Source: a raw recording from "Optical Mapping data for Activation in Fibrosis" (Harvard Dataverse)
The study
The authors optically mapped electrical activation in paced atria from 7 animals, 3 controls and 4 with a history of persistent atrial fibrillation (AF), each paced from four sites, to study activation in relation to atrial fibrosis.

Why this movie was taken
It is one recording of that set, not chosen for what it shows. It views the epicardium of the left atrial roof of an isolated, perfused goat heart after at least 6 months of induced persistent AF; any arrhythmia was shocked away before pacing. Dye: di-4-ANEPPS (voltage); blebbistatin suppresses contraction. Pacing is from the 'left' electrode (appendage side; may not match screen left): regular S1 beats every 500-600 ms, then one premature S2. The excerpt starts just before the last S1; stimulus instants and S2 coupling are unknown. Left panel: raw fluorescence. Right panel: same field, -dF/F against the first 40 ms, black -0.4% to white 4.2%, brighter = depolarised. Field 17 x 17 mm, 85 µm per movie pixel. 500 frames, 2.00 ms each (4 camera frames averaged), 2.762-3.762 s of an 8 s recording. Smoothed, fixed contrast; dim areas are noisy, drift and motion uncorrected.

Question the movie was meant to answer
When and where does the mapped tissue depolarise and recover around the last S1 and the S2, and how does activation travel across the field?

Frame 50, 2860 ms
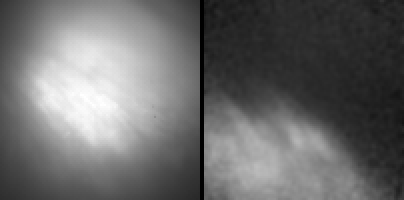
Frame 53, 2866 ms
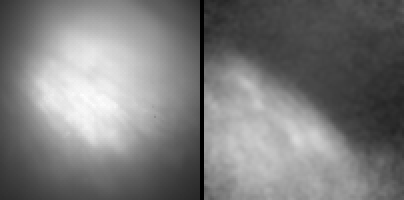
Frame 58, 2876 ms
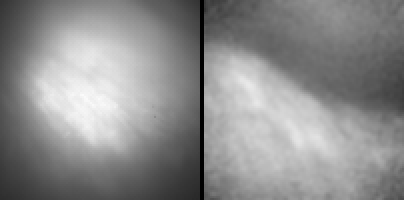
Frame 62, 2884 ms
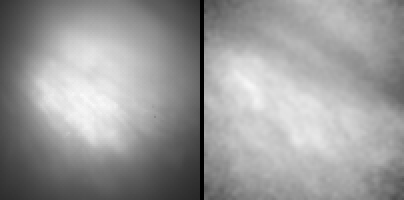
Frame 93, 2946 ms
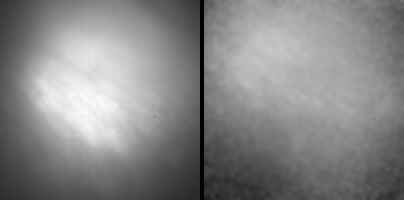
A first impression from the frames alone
A fixed line nearly stops transverse conduction in recovered tissue on both beats. Seen: on the S1 the front runs along the bundles at roughly 0.7-0.8 m/s, while its flank creeps below about 0.1 m/s and its upstroke weakens. Tissue within about a millimetre across the line fires 12-18 ms later, and excitation appears to come around the entry-side end. The S2 stalls at the same place about 253 ms later. Known: weak lateral coupling, fibrosis, a change in wall thickness or an abrupt fibre change can each cause this. Inference: because the delay is the same on a late diastolic beat and on a premature beat, it is structural rather than due to refractoriness. It behaves like a line of block that depends on wave direction, with a pivot at its end, and could anchor re-entry at another pacing site or coupling.

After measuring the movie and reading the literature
Fixed surface block line, possibly bypassed from below
In one goat heart with a history of atrial fibrillation, the electrical wave seen at the surface halts for about 10 ms at the same oblique line on both beats recorded, but the optical signal beyond the line is already rising by then, so the line may interrupt a surface layer and not the whole wall.

What cannot be settled comes first. There is no depth-resolved or contact recording, no histology, and no other pacing site of this heart. Layering, fibrosis, direction dependence and re-entry are therefore untested.

What is seen: in one recording, on 2 of 2 beats, a wave rises from the bottom at about 0.6-0.9 m/s and its right flank halts along an oblique line roughly parallel to the visible streaks. The steepest upstroke is 17.6 ms later 1.7 mm across the line on S1 and 17.7 ms later on S2, at 14 positions, and the line lies within about one pixel on both beats. The rise is pinned upstream and sweeps on around the lower-right end. The first reader was right about this. 'Creeping' flank speed is better read as a blurred step.

The reader missed that the delay depends on signal level. Over 1.7 mm it is only 0.3 ms at 10% of amplitude on S1 (1.5 ms on S2), 10-11 ms at 50%, and about 5 ms at 80%. A simulated surface-only step, smoothed comparably, keeps about 17 ms at the 10% level. Display smoothing and frame averaging therefore do not produce the step or the early rise. The one-second excerpt limits the count to two beats, and projection through depth is part of the question itself.

I think deeper muscle conducts beneath a surface discontinuity (about 0.55). Stray light is the main danger. In absolute fluorescence the early signal is nearly flat over 1-7 mm, as a veil would be; this counts against me. In favour, the far signal grows faster than its bright source (x2.6 against x1.45 on S2), the right strip is lower than the top right at similar brightness, and in G19013 a matched bright source gives a far signal of 0.43% on S1 but 0.08% on S2. Light could still supply perhaps a third of it here.

The structural argument is weak as a test: S2 met tissue at 4-6% of peak. Normal overlapping bundles and fibrosis cannot be separated.

Steps with slow pre-rise occur in 3 of 4 AF hearts viewed and 0 of 2 controls, apart from an artefact spot. AF heart G19003 lacks them. A fixed place on both beats was measured only here. I make no group claim.

The nearest paper opened, PMC8496790, already describes fixed slow regions and direction-dependent lines of block in this dataset, one on both S1 and S2. Single-layer block is known from two-sided electrodes (PMC10889286). What is left is one paced optical example in which a mid-upstroke line of block almost disappears at the foot of the upstroke: a new case of a known kind.

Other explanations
(1) Full-thickness line of near-block, bypassed only around its end (reader's version), with stray light giving the pre-rise: explains the step, pinning and turning, and the flat absolute profile; does not explain the non-proportional time course. About 0.2.
(2) Real step, with the pre-rise mainly electrotonic or passive: possible near the line, unlikely to be flat over 7 mm. About 0.05.
(3) Depth boundary with no real delay: amplitude changes little across the line while the main upstroke is about 10 ms late by half-rise. About 0.1, since mixed-depth signals affect every threshold.
(4) Uniform slow transverse anisotropy with no discontinuity: the pinned, fading peak argues against. About 0.05.
(5) Other or mixed: about 0.05.
Cause is a separate question and untested: normal overlapping roof bundles, fat or wall-thickness change, abrupt fibre change, and fibrosis are not separable here. The equal delay on two beats agrees with structure, but S2 met recovered tissue and so scarcely tested refractoriness.

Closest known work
Nearest, opened: PMC8496790, same dataset. Same: fixed slow regions and lines of block in AF goats, with structural explanations. Differs: no upstroke-shape or layer reading. 
PMC10889286 (opened at passages): block confined to one layer in human right atrium, defined as 12 ms or more between electrodes; same concept, two-sided electrodes, not optical. 
PMC7047215 (opened at passages): model plus human mapping; epicardial fibrosis causes endo-epicardial dissociation, citing goat work on outer-layer fibrosis; AF, not paced beats. 
PMC4400155 (opened at passages): rabbit ventricle; the optical upstroke contains depth-weighted and lateral-scatter parts. 
PMC6798176 (opened, search terms found only references): no use made. 
PMC11993803 and PMC7074567: abstracts only.
Left as new: in one paced goat recording, a fixed step by mid-upstroke that almost vanishes at the 10% level.

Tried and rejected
Exponential-kernel scatter/glare model of the far signal: best R2 0.37, many negative. This does not exclude a veil, because the absolute profile is nearly flat. 
Smoothing as the source of the step or pre-rise: simulated, rejected. 
'Slow transverse creep below 0.1 m/s': the peak is pinned and fades, so it is better described as a blurred step. 
My earlier statements withdrawn: that the signal growing toward the top right argues against glare, and that the 80% times are as discontinuous as the 50% times. 
Raw-panel landmark at the line: streaks are roughly parallel, no dedicated feature shown; the lattice in the high-pass image is taken to be a resampling or compression pattern. 
Ten literature searches, open PMC subset only.

